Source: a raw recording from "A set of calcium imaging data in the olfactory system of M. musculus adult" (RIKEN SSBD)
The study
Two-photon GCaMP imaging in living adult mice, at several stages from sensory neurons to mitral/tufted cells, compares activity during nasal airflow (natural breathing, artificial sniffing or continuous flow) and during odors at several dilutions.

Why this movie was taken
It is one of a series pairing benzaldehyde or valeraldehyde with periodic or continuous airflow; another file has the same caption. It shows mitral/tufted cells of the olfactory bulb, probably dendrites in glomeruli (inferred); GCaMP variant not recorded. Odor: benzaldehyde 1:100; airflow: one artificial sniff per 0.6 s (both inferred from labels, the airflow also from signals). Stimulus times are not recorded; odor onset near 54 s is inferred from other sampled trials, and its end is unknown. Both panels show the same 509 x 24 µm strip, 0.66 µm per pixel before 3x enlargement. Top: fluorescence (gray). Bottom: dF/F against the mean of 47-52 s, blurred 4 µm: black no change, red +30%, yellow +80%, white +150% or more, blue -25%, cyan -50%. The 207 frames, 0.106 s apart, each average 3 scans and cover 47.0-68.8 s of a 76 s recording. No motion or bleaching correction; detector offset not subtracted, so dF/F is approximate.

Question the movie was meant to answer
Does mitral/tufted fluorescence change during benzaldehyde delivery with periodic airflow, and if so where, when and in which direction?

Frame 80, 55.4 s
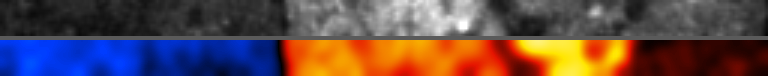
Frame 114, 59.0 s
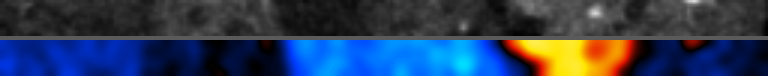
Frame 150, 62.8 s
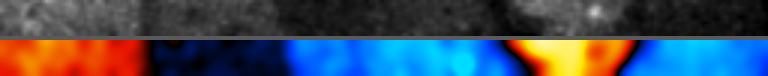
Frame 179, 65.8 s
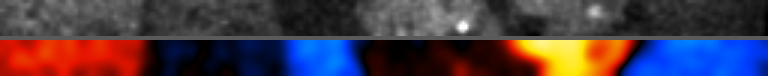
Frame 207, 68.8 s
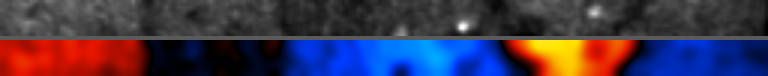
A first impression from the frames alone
After silence, the central glomerulus resumes sniff-locked bursts about half a cycle from its old phase. Seen: before odor the central and beyond-gap tufts burst together, about 0.15 s before the outermost glomerulus. From 63.6 s the central tufts recover and by 65.4 s peak about 0.2 s after the outermost ones. When weak beyond-gap pulses return near 66-67 s they sit about 0.3 s from the central peaks. Outermost and beyond-gap stay near their old timing, so the central glomerulus is the one that moved. My notes record that the shift repeats in the second benzaldehyde trial and is absent with valeraldehyde. Established: airflow alone drives sniff-locked output-cell activity. Inference: odor history may leave a glomerulus-specific timing change, through altered sensory drive at another part of the airflow cycle, or inhibition occupying the former phase. Recovery to near-normal amplitude at the wrong phase argues against simple incomplete adaptation.

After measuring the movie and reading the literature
After odor, one glomerulus returns half-cycle off
In both benzaldehyde trials checked, one smell-processing unit of a mouse brain that the odor had silenced started pulsing with the airflow again at full strength, but about half a cycle away from its old timing, for an unknown reason.

The cause of this effect cannot be tested here: there is no odor-clearance trace, no imaging of sensory axons and no block of inhibition. The timing change itself is clear, in 2 of 2 benzaldehyde trials with pulsed air, for one glomerulus in what is presumably one mouse.

Each glomerulus gathers the dendrites of output cells that listen to one type of odorant receptor. Air pulses alone make several glomeruli flash once per 0.6 s, each at its own point of the cycle. Benzaldehyde first excites the central glomerulus, then silences it. About three seconds after the odor effects end, its pulses return at full size with the same outline, but at phase 0.29 instead of 0.765, and in the other trial 0.33 instead of 0.79. Without odor its phase never strayed by more than 0.009 cycle in 110 windows. With valeraldehyde, which does not silence it, the phase is unchanged in 2 of 2 trials. The outermost glomerulus moves by at most 0.05 cycle and the beyond-gap one ends near its old timing, so the airflow clock did not jump. Averaging three scans per frame cannot produce the shift: odd and even frames agree, and synthetic pulses of fixed phase are recovered correctly.

Several measurements narrow the first reader's account. The advance begins during odor: the first odor cycle is already early, and the last pulses before silence sit about two thirds of the way to the new phase. The beyond-gap glomerulus was silenced too, yet returned near its old phase, so silence alone is not the cause. The new phase creeps later at the end, so it may be relaxing. A fainter neighbor also shows displaced pulses, but too weak to separate from scattered light.

Two explanations are close. Odor history may leave an after-effect in this glomerulus, through its input or through inhibition filling its old slot. Or leftover benzaldehyde may still set its phase. The abrupt changes in three neighbors at odor end favor the first. The gap tuft, about four times above baseline to the end, favors the second, and no region can be called fully back to baseline. A hidden second output-cell type remains possible.

The nearest paper that I opened shows mitral cells advancing their phase during odor. What is left is the persistence of a larger shift after odor and silence. The probable source paper could not be opened and may describe it. I agree that reduced gain alone does not explain a normal-sized pulse at the wrong time; the claim about inhibition is untested.

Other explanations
1. Residual benzaldehyde still sets D's phase. FOR: E stays about 4x baseline to the end in 115 and 114, and about 3-4x in continuous trial 113; the in-odor phase of D (0.43-0.48) already lies two thirds of the way to the new phase (0.29-0.33). AGAINST: A, B and F leave their odor state at once; E's pulses leave their odor phase. About 38%.
2. Two output populations in one glomerulus, the original one still silent (mitral and tufted cells prefer different phases: established). AGAINST: equal amplitude, similar width, map correlation 0.98. About 12%.
3. Airflow command changed. AGAINST: A moves at most 0.05 cycle, F returns near its old phase, valeraldehyde trials hold phase. A is not a perfect clock: it moves 0.03-0.06 cycle in valeraldehyde trials too. About 3%.
4. Optics or processing: overlying structure, bleed, motion, the three-scan averaging. AGAINST: D's pulse is the largest after odor and fills the same outline; split-frame and synthetic tests. About 3%.
5. Trial variability: maximum 0.009 cycle without odor. Under 2%.

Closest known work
Nearest opened: PMC7378796, putative mitral cells fire earlier in the sniff DURING excitatory odor (269 to 207 ms in anesthetized mice), putative tufted cells hold their time. Same: odor-linked advance. Left as new: a larger displacement that persists after odor effects end and after a silent gap, at full amplitude, in one glomerulus.
PMC4672005 (opened): adaptation over seven sniffs lowers and slightly delays responses; within odor only.
PMC4585128 (opened): 30 s odor lowers later odor responses for minutes, attributed to receptor neurons; amplitude, not airflow phase.
PMC8369031 (opened): review; preferred phase shifts with inhalation frequency, not odor history.
PMC13116878 (opened): basal glomerular activity partly driven by airflow; no phase result in passages found.
PMC8059884 (opened): diverse glutamate timing during odor.
Iwata et al. 2017 (no PMC id, not opened): probable source; overlap unchecked.
Opened papers were read in part, not whole.

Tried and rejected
Exactly 0.6 s per cycle (adds about 0.05 cycle of false drift; fitted period used). Frame repeats and saturation. Detrending choice, three-scan averaging, frame parity and a recovering envelope. Odor-free scatter (110 windows). Airflow phase jump. Bleed into D from neighbors: none carries pulses of D's size at that phase. Gradual slide from old to new phase after odor: not seen. My earlier wording that neighbors left the odor state was too broad: they change at once but do not reach baseline. Eight literature searches found no post-odor phase displacement; searches then ran out.

